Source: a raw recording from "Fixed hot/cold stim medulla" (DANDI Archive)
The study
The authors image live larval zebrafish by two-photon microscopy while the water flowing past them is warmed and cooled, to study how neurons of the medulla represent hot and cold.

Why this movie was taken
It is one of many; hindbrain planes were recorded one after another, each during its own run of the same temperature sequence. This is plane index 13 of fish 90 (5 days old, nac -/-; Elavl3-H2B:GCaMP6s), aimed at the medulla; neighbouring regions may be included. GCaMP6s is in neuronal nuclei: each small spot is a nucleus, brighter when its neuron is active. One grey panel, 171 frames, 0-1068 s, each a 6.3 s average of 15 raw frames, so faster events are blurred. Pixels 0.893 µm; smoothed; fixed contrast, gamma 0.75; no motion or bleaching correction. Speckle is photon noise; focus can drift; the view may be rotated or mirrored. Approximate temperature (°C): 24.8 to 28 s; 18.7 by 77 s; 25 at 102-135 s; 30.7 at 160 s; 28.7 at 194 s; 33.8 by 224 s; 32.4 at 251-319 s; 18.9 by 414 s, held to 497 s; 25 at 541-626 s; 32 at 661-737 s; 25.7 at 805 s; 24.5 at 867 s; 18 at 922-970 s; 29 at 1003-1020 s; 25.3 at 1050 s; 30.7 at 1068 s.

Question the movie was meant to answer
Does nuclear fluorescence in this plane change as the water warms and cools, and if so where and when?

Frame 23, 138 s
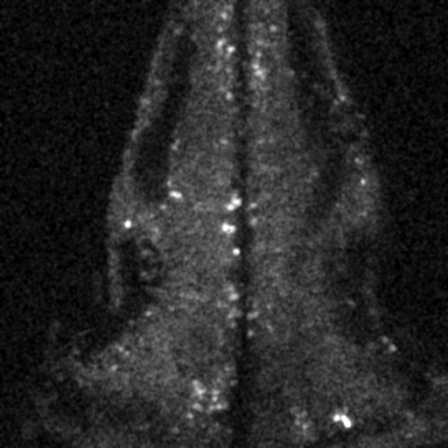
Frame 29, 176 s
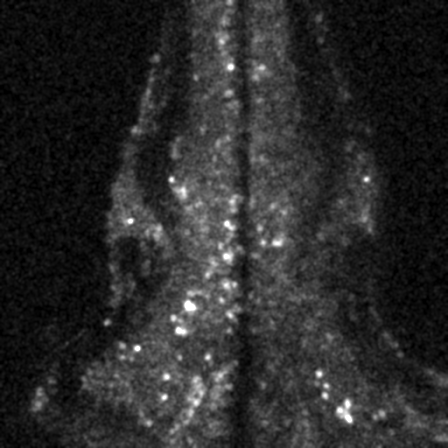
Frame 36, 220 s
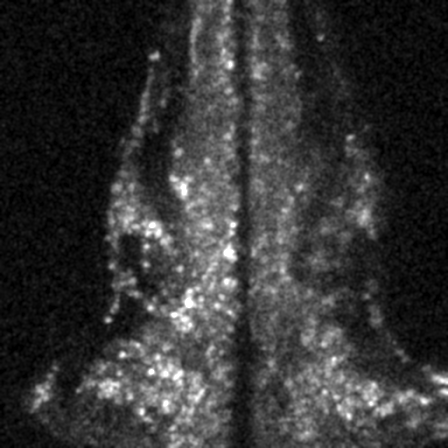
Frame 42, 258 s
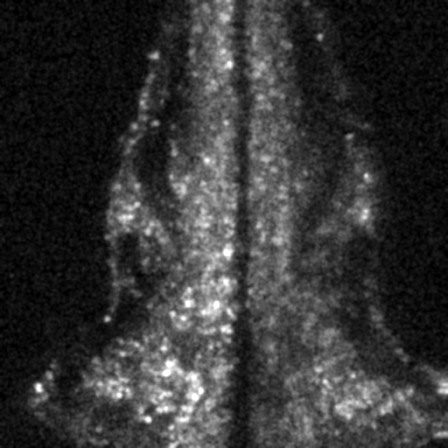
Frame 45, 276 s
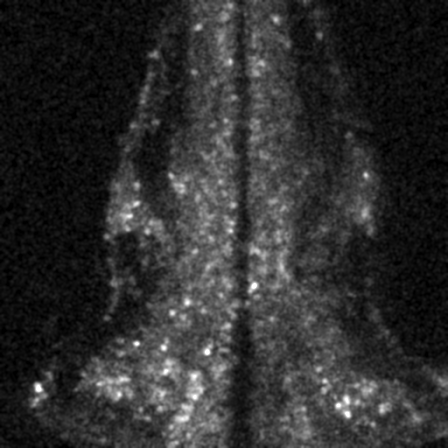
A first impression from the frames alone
The same lateral nuclei fire transiently each time the water returns from cold, but hardly at all when warming starts from neutral. Frames: the same positions light at about 106-119, 515-553 and 993-1005 s. They fade at 131 and 565 s in steady 25 °C water without a matching outline change. Warming from neutral (135-160, 626-641 s) gives little or a weaker response. Inference: these cells may signal the end of cold through post-inhibitory rebound or release from adaptation, not warming or a set temperature. In two cycles they lead the wider hindbrain activity, so they could be an early relay. The weaker response from neutral could instead mean they respond only in a lower temperature range. Their identity (medullary or ganglionic) is open.

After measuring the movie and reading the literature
Edge cells flash after cold, but not only then
Four nerve cells at one side of a baby zebrafish's hindbrain tend to flash most strongly when cold water returns to neutral, but three of them also lit once on warming from neutral and the microscope's focus moved with the temperature, so a special "end of cold" signal is not shown.

Four cells at the left edge of the hindbrain flash as the water returns from cold: 11 of 12 cell-events clear a 5-SD threshold, with peaks near 119, 534-540 and 999-1005 s. Weaker right-side spots peak at about the same times. That much is seen.

The claimed selectivity is only partly there. Warming from neutral gives 0 of 4 cells at 135-165 s but 3 of 4 at 626-661 s, and one in a last ramp that the movie cuts short. One cell, E, also lights in 2 of 2 coolings from neutral; A is at threshold there. Only C passes exclusively on return from cold. The decisive tests, equal-rate ramps from several starting temperatures with volumetric imaging, cannot be run on these data.

The focus also moves. Outline components of the two sides agree at r = 0.996 and cycle with the stimulus. The fades in cycles 2 and 3 coincide with a large loss of texture match. Neighbouring cells F and G light, dim and relight around the structural extreme in constant 25 °C water. The same fish's plane 2 travels through very different anatomy. No axial correction was applied, so the raw data could by themselves create or end some transients; 6.3 s averaging cannot explain the repeated positions.

Focus is not the whole answer, and my own first test overstated it. Given temperature history, a model without structure predicts brightness about as well (r 0.49-0.60) as structure does (0.55-0.62); together they reach 0.71. Matched planes show real activity. At 132-150 s the local texture matches 635-641 s at 0.96, yet the cells average 0.02 against 0.24. At 106-119 s against 25-50 s the match is 0.97 and brightness 0.39 against 0.19. Against this, the right side matches only 0.76 in the first pair and 0.73 in a cold-to-lit pair.

I therefore infer real, brief thermal activity, strongest but not exclusive after cold, seen through a moving plane (60%). A true return-from-cold signal is 20%, ordinary warming or middle-temperature tuning 10%, pure focal sweep 8%. Rebound, adaptation, relay role and cell identity are untested. The lead over wider activity appears in two cycles but shares the confound.

Nothing outside this plane tests it: in five other movies event-locked nuclei show no consistent excess over shifted windows, and such windows also find 3-36 nuclei here. The record does not mention the effect; the source paper was not found. PMC7318612 covers the axial confound and PMC9946826 thermal coding in mouse cortex. What remains is a modest sighting in one plane of one fish.

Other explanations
1. Return-from-cold signal by rebound or release from adaptation (about 20%). For: 11 of 12 cell-events on return; 0 of 4 cells at 135-165 s; C exclusive; cycle-1 fade in a visible plane. Against: 3 of 4 cells respond from neutral at 626-661 s; E responds to cooling 2 of 2; focus changes at two of three fades. Mechanism wholly untested.
2. Pure focal sweep past steadily bright nuclei (about 8%). For: structure predicts brightness; F and G relight. Against: the matched-plane brightness differences above.
3. Ordinary adapting warming response or middle-temperature tuning, without meaningful focus effect (about 10%). For: temperature history predicts nearly as well as structure. Against: 0 of 4 cells at 135-165 s and on cooling from warm; focus is known to move.
4. Temperature-dependent, calcium-insensitive nuclear brightness (about 2%). Against: neighbouring nuclei do not follow and 25 °C gives different levels.
Chance selection applies to all: cells were chosen because they lit; shifted windows find 3-36 three-times-repeating nuclei in this movie.

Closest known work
PMC7318612 (opened, passages) is nearest on the confound: axial shifts of several micrometres alter single-plane two-photon signals and need a reference volume and anatomical channel. Same: axial motion linked to the experimental variable. Differs: running mice and synapses, not temperature and fish nuclei.
PMC9946826 (opened, passages) is nearest on the biology: mouse cortical responses to cooling and/or warming from an adapted 32 °C. Same: calcium imaging of thermal responses. Differs: species, area, 2 s stimuli; passages read do not describe a return-from-cold class.
PMC4843090 (search text only, a check, not opened): cockroach antennal thermoreceptors excited by cooling, inhibited by warming.
Left as possibly new: only the sighting of four left-side cells in one plane of one fish that favour return from cold.

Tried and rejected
My first reading, that focus largely decides the flashes, was weakened: an instantaneous temperature/rate model gave r = 0.15, but a temperature-history model gives 0.49-0.60, close to structure's 0.55-0.62. In-plane motion: about 5 px or less and corrected; cluster persists. Averaging and display: 6.3 s averages blur onset by about one frame and fast order, smoothing merges neighbours, and clipping can flatten peaks (0.055% of pixels at 255), but none creates spots repeating at four positions; lack of axial correction can create or end apparent transients. Single-template texture: biased to its own event. Matching plane 2 to plane 13: correlations 0.81-0.89 in sampled frames, too weak to identify cells. Window choice: e1 texture first included fading frame 21; redone with frames 18-20. Ganglion or medulla: not resolvable.

